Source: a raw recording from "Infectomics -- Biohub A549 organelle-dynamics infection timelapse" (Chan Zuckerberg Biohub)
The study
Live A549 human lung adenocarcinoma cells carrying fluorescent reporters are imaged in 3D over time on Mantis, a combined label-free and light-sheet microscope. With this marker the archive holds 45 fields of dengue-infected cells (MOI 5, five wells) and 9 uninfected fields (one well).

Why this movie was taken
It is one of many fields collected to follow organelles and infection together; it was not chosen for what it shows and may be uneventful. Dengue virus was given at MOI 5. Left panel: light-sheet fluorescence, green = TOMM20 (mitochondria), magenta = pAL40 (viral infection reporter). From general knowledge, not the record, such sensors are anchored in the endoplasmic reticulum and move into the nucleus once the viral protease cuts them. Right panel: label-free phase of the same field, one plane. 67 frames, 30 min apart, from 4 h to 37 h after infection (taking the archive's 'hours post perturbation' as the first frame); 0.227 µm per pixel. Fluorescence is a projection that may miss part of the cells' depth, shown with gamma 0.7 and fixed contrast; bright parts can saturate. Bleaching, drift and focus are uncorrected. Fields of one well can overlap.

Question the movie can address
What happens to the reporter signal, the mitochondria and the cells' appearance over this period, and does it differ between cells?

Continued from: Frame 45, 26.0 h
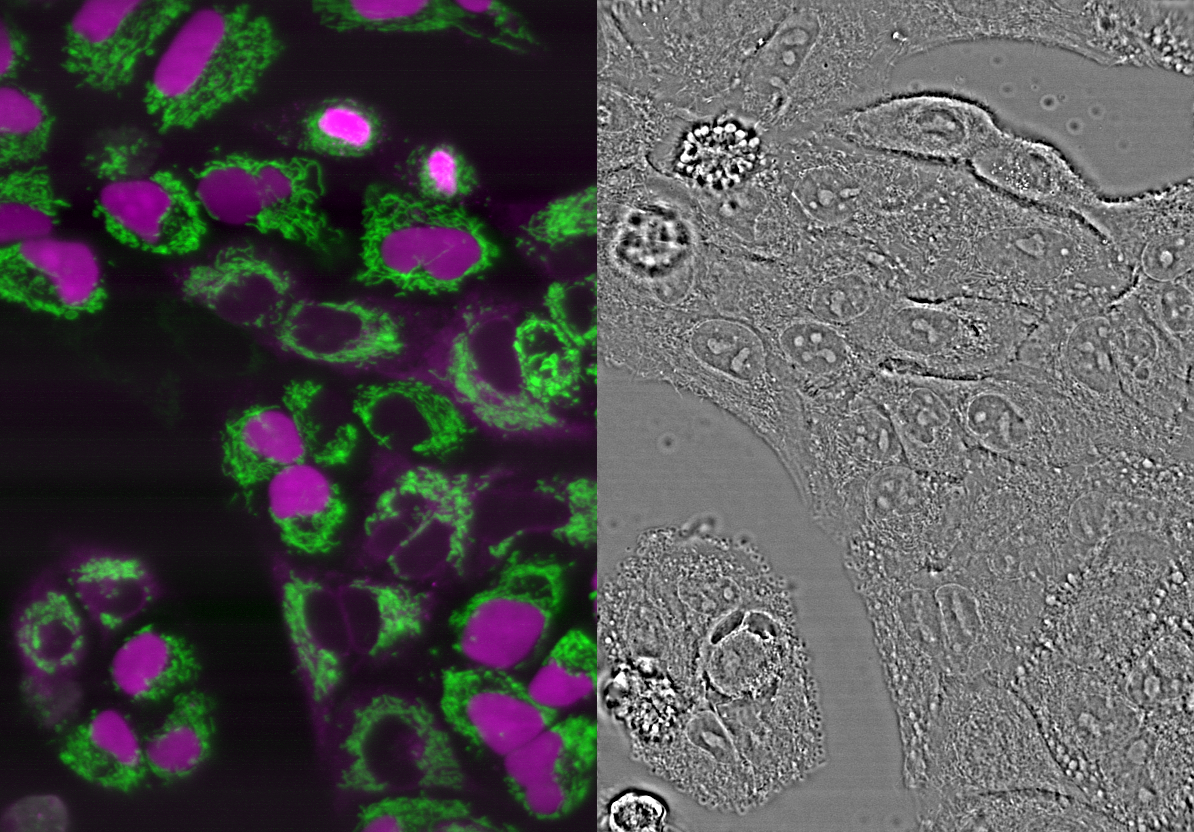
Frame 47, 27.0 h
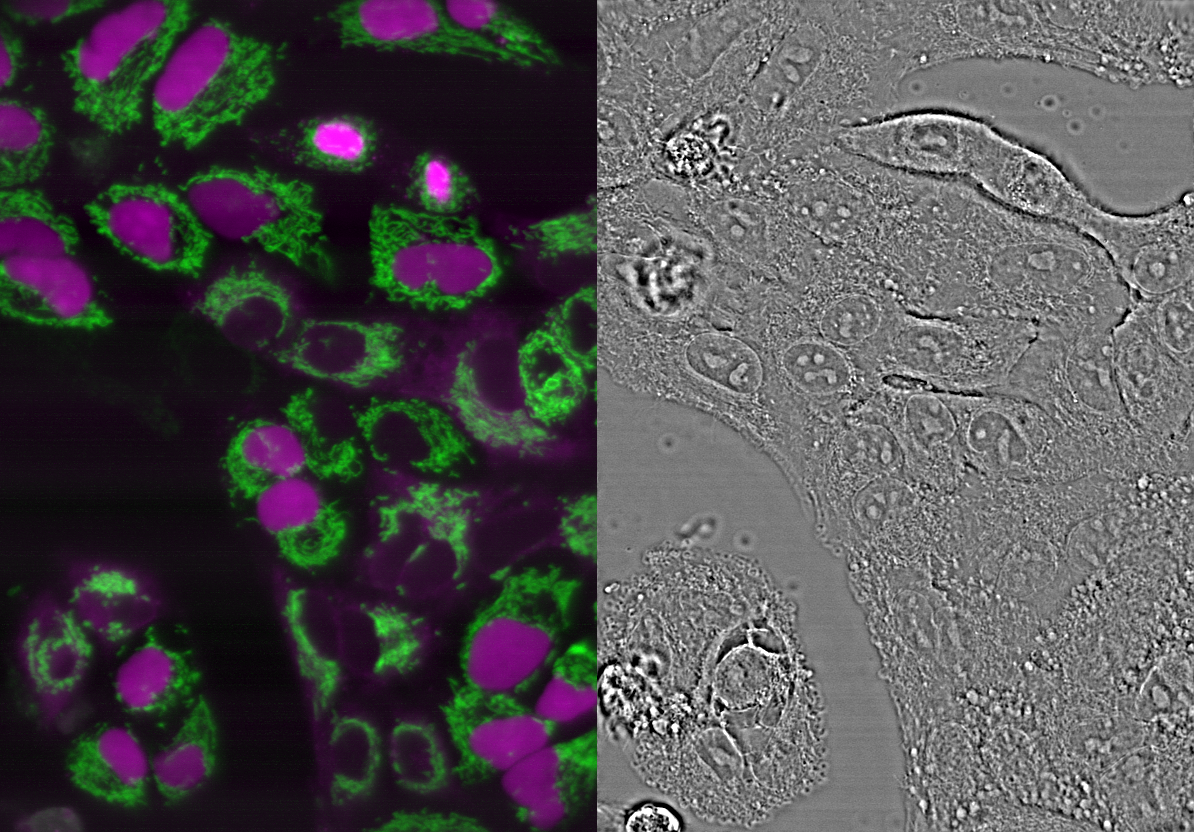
A reporter-dark cell near the bottom of the main island completes mitosis, so this lineage is still cycling more than a day into the experiment. At 26.0 h its mitochondria form an open ring around a dark nucleus. By 26.5 h the cell is rounded and refractile, with TOMM20 condensed into an oval and what may be separating chromosomes at its centre. By 27.0 h two daughters lie side by side, each with mitochondria outlining a dark nucleus. This is another mitosis that does not load nuclei with reporter.

The upper-island corpse loosens from a tight cluster of blebs into a smaller, ragged remnant by 27.0 h as its last TOMM20 haze fades, so it is probably fragmenting after death rather than rounding for mitosis. The older mass beside it has drifted in over the island and looks more ragged at 27.0 h, but a loose corpse turning or leaving the focal plane would look the same.

Surviving positive cells keep tubular networks. One lobed nucleus becomes a smoother oval, so its indentation was reversible, perhaps from pressure by the packed mitochondria and cytoskeleton. Refractile granules look more prominent in the lower island, but focus may contribute.

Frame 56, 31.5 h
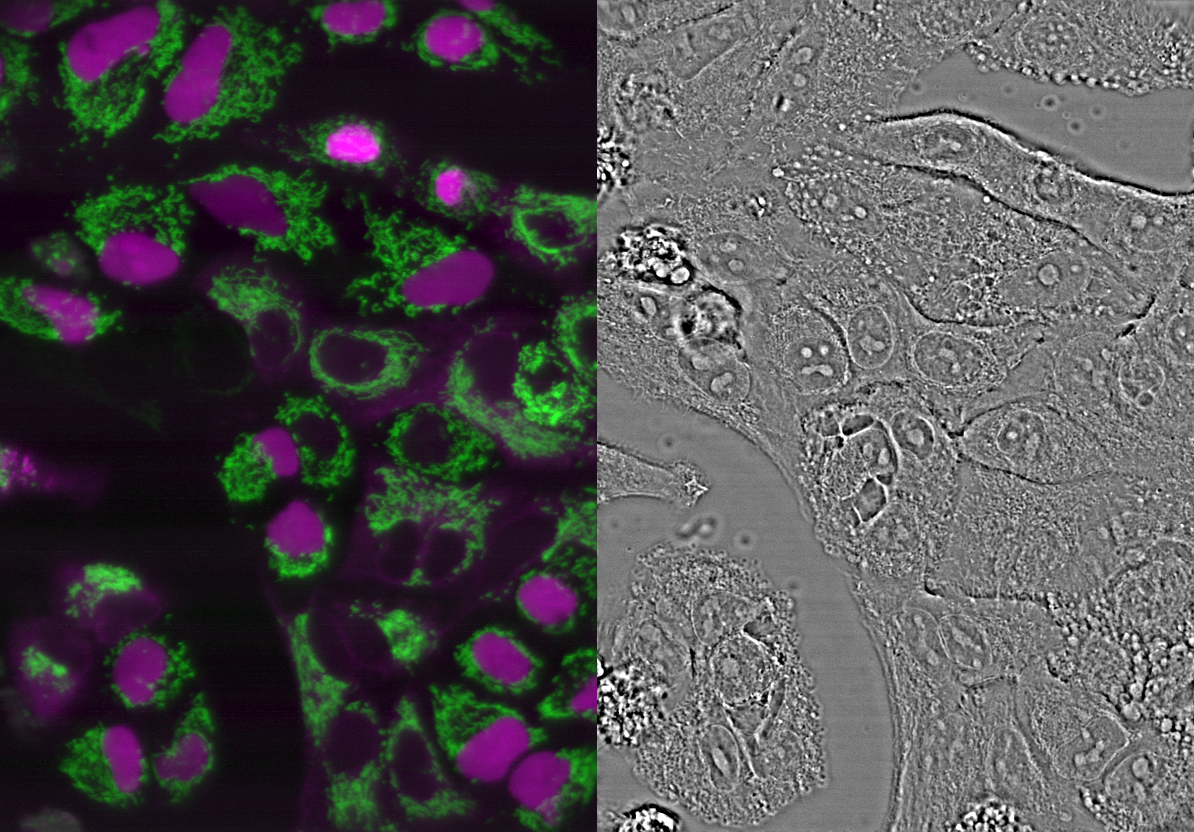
Reporter-positive cells now follow opposite fates: some die while others still divide. The overlapping pair in the upper island are sisters from the 17.0 to 17.5 h division, and both keep filled nuclei and tubular mitochondria through 30.0 h, although the upper nucleus has dimmed by about a third since 22.5 h. By 30.5 h the upper sister is a cluster of refractile blebs with hazy TOMM20 and reporter fragments, probably apoptosis, without obvious earlier mitochondrial fragmentation; the lower sister survives. A positive cell cut by the bottom margin also becomes a blebbed mass by 30.5 h. In the lower island, a positive cell is rounded at 30.5 h as its nuclear signal disperses, is two blebbing daughters by 31.0 h, and has two filled nuclei by 31.5 h. A positive cell at the top margin does the same. Mitosis and re-import thus remain possible almost a day after nuclear signal first appeared.

Lacy seams open between mid-island cells at 29.0 to 30.0 h, then merge into angular clefts around the upper of two positive sisters, whose nucleus narrows. Seams elsewhere and the small colony's clefts recede, so this looks more like reversible junction or membrane remodelling than committed death. Reporter-dark neighbours stay dark.

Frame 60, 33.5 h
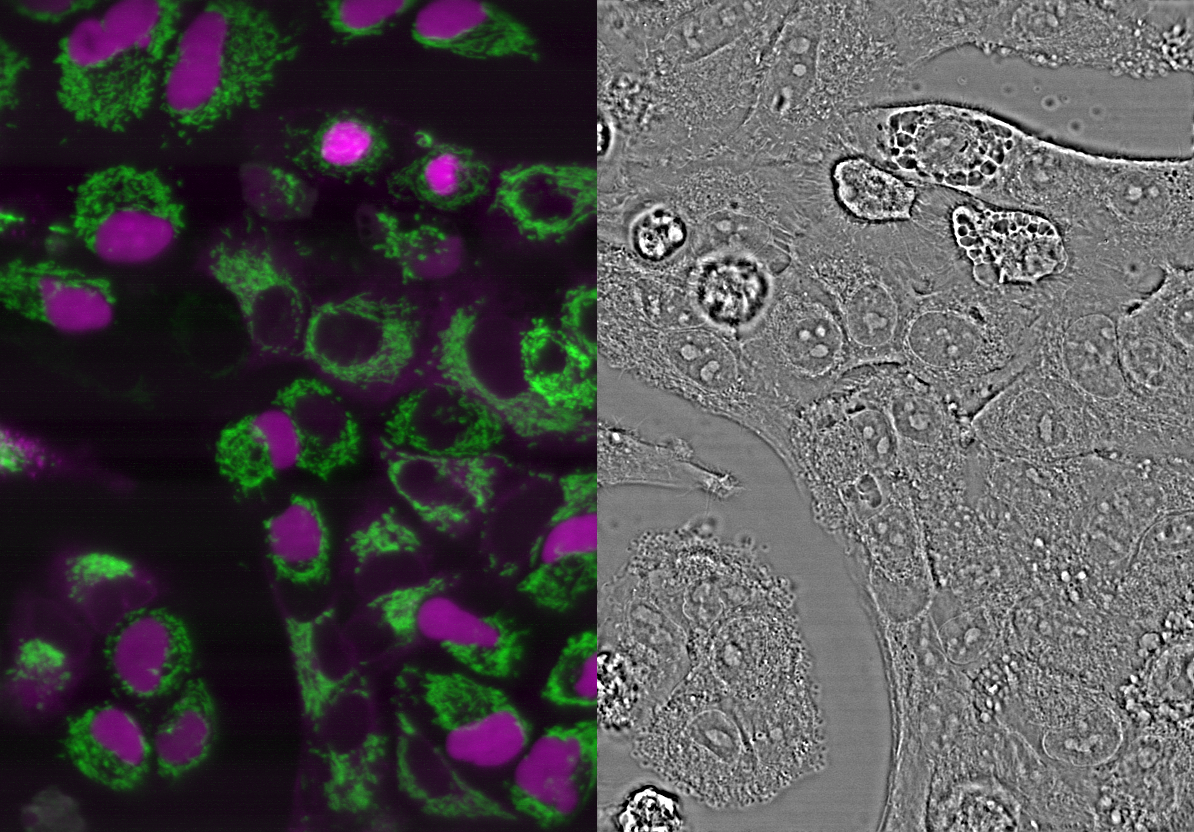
Two large reporter-positive cells in the upper island now collapse within the same half hour, probably by apoptosis. They are sisters, born when the cell beneath the spindly one divided at 11.0 h, so a shared inherited state, such as viral load, may have set their timing. Through 33.0 h both keep filled nuclei and long mitochondrial tubules, although their nuclear reporter has faded since about 18.5 h, to roughly a third in the left cell and half in the right, and the left nucleus transiently pinches off a lobe. By 33.5 h each is a shrunken, irregular body, the right one with large vacuoles or blebs. Their nuclear reporter falls to a dim haze and TOMM20 to sparse short pieces, so fragmentation accompanies collapse rather than preceding it by hours. Early mitosis is less likely given the small, ragged shapes, but one frame cannot exclude it.

The spindly lineage's left daughter fills with vacuoles from 32.5 h, yet keeps a bright nucleus and mitochondria. This could be stress or approaching death. The mid-island clefts largely close around their still-positive cell, supporting reversible remodelling there.

A reporter-dark cell rounds by 32.0 h and is two daughters by 32.5 h, both with dark nuclei. The visible interior deaths so far have struck reporter-positive cells, consistent with a viral contribution but not proof.

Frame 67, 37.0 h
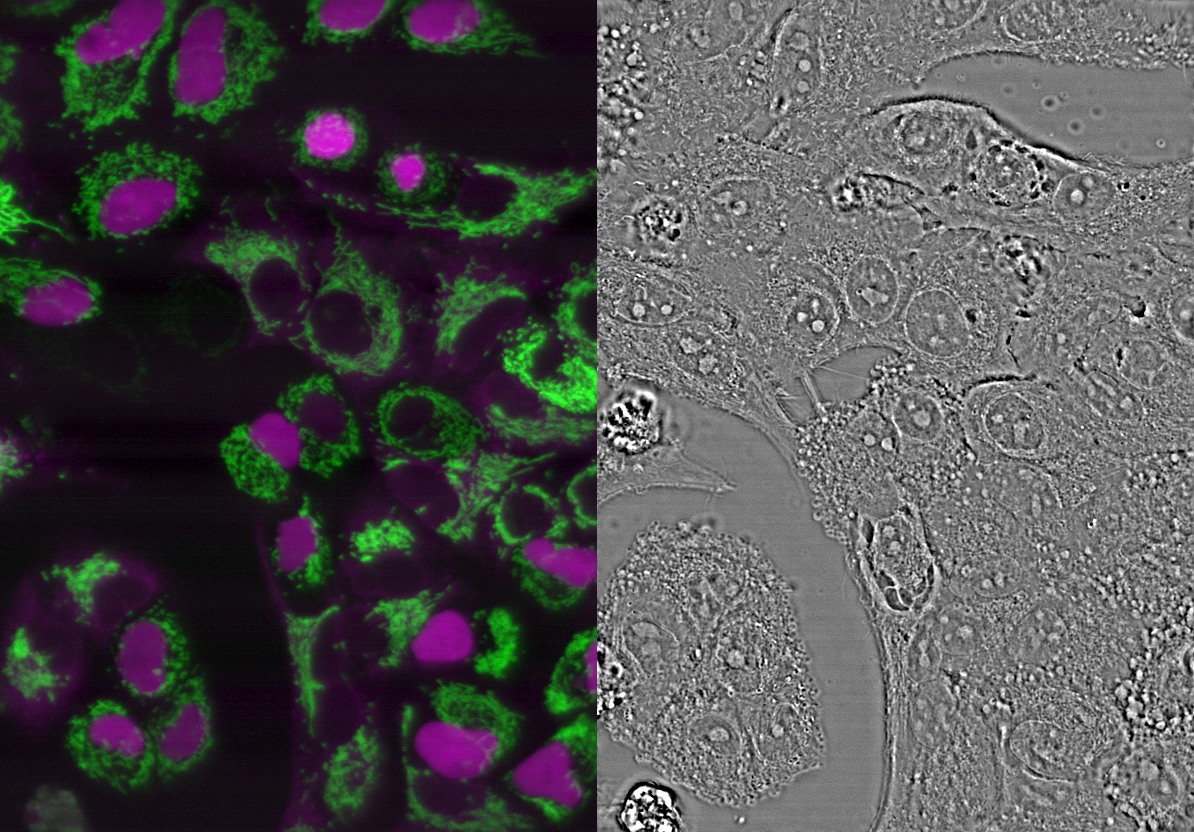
The two collapsed reporter-positive cells do not recover, which confirms death over mitosis. Their TOMM20 is nearly gone by 34.5 h, and their bodies shrink to debris by 37.0 h. A reporter-dark neighbour extends a long process studded with mitochondria alongside their former site by 36.0 h, probably spreading as space opens.

The vacuolated spindly lineage survives. The left daughter's vacuoles largely clear by 37.0 h, while the right is vacuolated from about 35 h; both nuclei stay bright, so vacuolation looks like reversible stress rather than committed death. In mid-island, new clefts open by 36.0 h around the lower of the two positive sisters and its nucleus narrows, while the upper sister, which had the earlier clefts, stays closed and intact. Both sister pairs thus show the same change one after the other, as if they inherit a similar state but reach it at different times.

Two reporter-dark cells near the right margin probably divide, one between 35.0 and 36.0 h and the other by 37.0 h; the daughters' nuclei stay dark. Most positive cells keep tubular mitochondria. Overall, probable protease activity coexists with mitosis and intact networks in many cells, while visible interior deaths remain concentrated among positive ones.

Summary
These A549 cells kept behaving as a dividing epithelium while dengue probably began translating its proteins in many of them. If pAL40 works like related sensors, the viral protease NS2B-NS3 frees it from the ER so that it enters the nucleus. At 4 h nearly all nuclei excluded it. It first filled a few nuclei by 8.5 to 9 h, close to the 8 h onset reported for a similar sensor [PMC9640912], and reached many more by 12 h, while neighbours stayed dark. Positive cells still divided, from about 11 h to 31 h. Reporter dispersed at mitosis and then reloaded both daughter nuclei, usually within about 30 to 60 min, so the signal passed down lineages. Reporter-dark divisions gave dark daughters. Mitochondria shortened and scattered at mitosis, then regrew as tubules. Positive cells at the margins probably began dying at about 21 h. Within view, positive cells collapsed at about 24, 25.5 and 30.5 h, and two more at 33.5 h, losing reporter and TOMM20. Many other positive cells remained intact at 37 h.

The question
The movie answers partly. Reporter behaviour is clear: nuclei are mostly dark at 4 h, some are filled by 9 h, and positive and dark cells coexist at 17, 26 and 37 h. In two uninfected fields of this experiment nuclei stayed dark in the frames checked from 4 to 37 h, even after divisions, so nuclear filling most likely reports infection. In several cells the nuclear signal peaked near 18 to 22 h and then faded, in one survivor to about 40%; bleaching, turnover and lower synthesis cannot be separated. Mitochondria in positive interphase cells stay largely tubular, without lasting fragmentation or obvious elongation; short pieces accompany mitosis (17 h) or collapse (33.5 h). A crude length measure found no consistent difference between positive, dark and uninfected cells, but it registered even mitotic shortening only weakly. The oddest mitochondria, with persistent rings, were in a reporter-dark, TOMM20-rich cell. In phase, most cells stay flat, but some develop clefts or vacuoles or become blebbed corpses (26 h). All five interior deaths seen were of positive cells, but a few cells also died in the uninfected fields, so a viral role in death is not proved.

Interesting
1. Reporter-dark lineages persist beside positive cells, and no clear second wave appears by 37 h. Several dark cells contain cytoplasmic reporter, so lack of sensor may not explain them. They could have escaped infection, restrict it or be protected by interferon. I am confident of the pattern but not the cause. Staining for NS3 and double-stranded RNA, then blocking interferon signalling with a JAK inhibitor, would test this.

2. The spindly cell's daughters took from 19.5 h to about 21.5 and 23.5 h to reload their nuclei fully, far longer than other daughters. This could reflect a large reporter pool, slow respreading or impaired nuclear import. I am fairly sure of the delay, though it is one division. An inert nuclear-import reporter in infected and uninfected cells would separate these causes.

3. Sisters often shared a fate. The two cells that collapsed at 33.5 h were sisters born at 11 h. Clefts surrounded one mid-island positive sister at 29 to 32 h and the other at 36 h, and vacuoles filled one spindly daughter and then the other. Yet each division of the large upper pair (15.5 to 17.5 h) left one daughter that died and one alive at 37 h. Sister death times are correlated in drug-treated leukaemia cells [PMC6303304]; inherited viral load could do the same here. I am confident of the lineages, but there are too few for a rule. Tracking many sister pairs in infected and uninfected wells would test it.

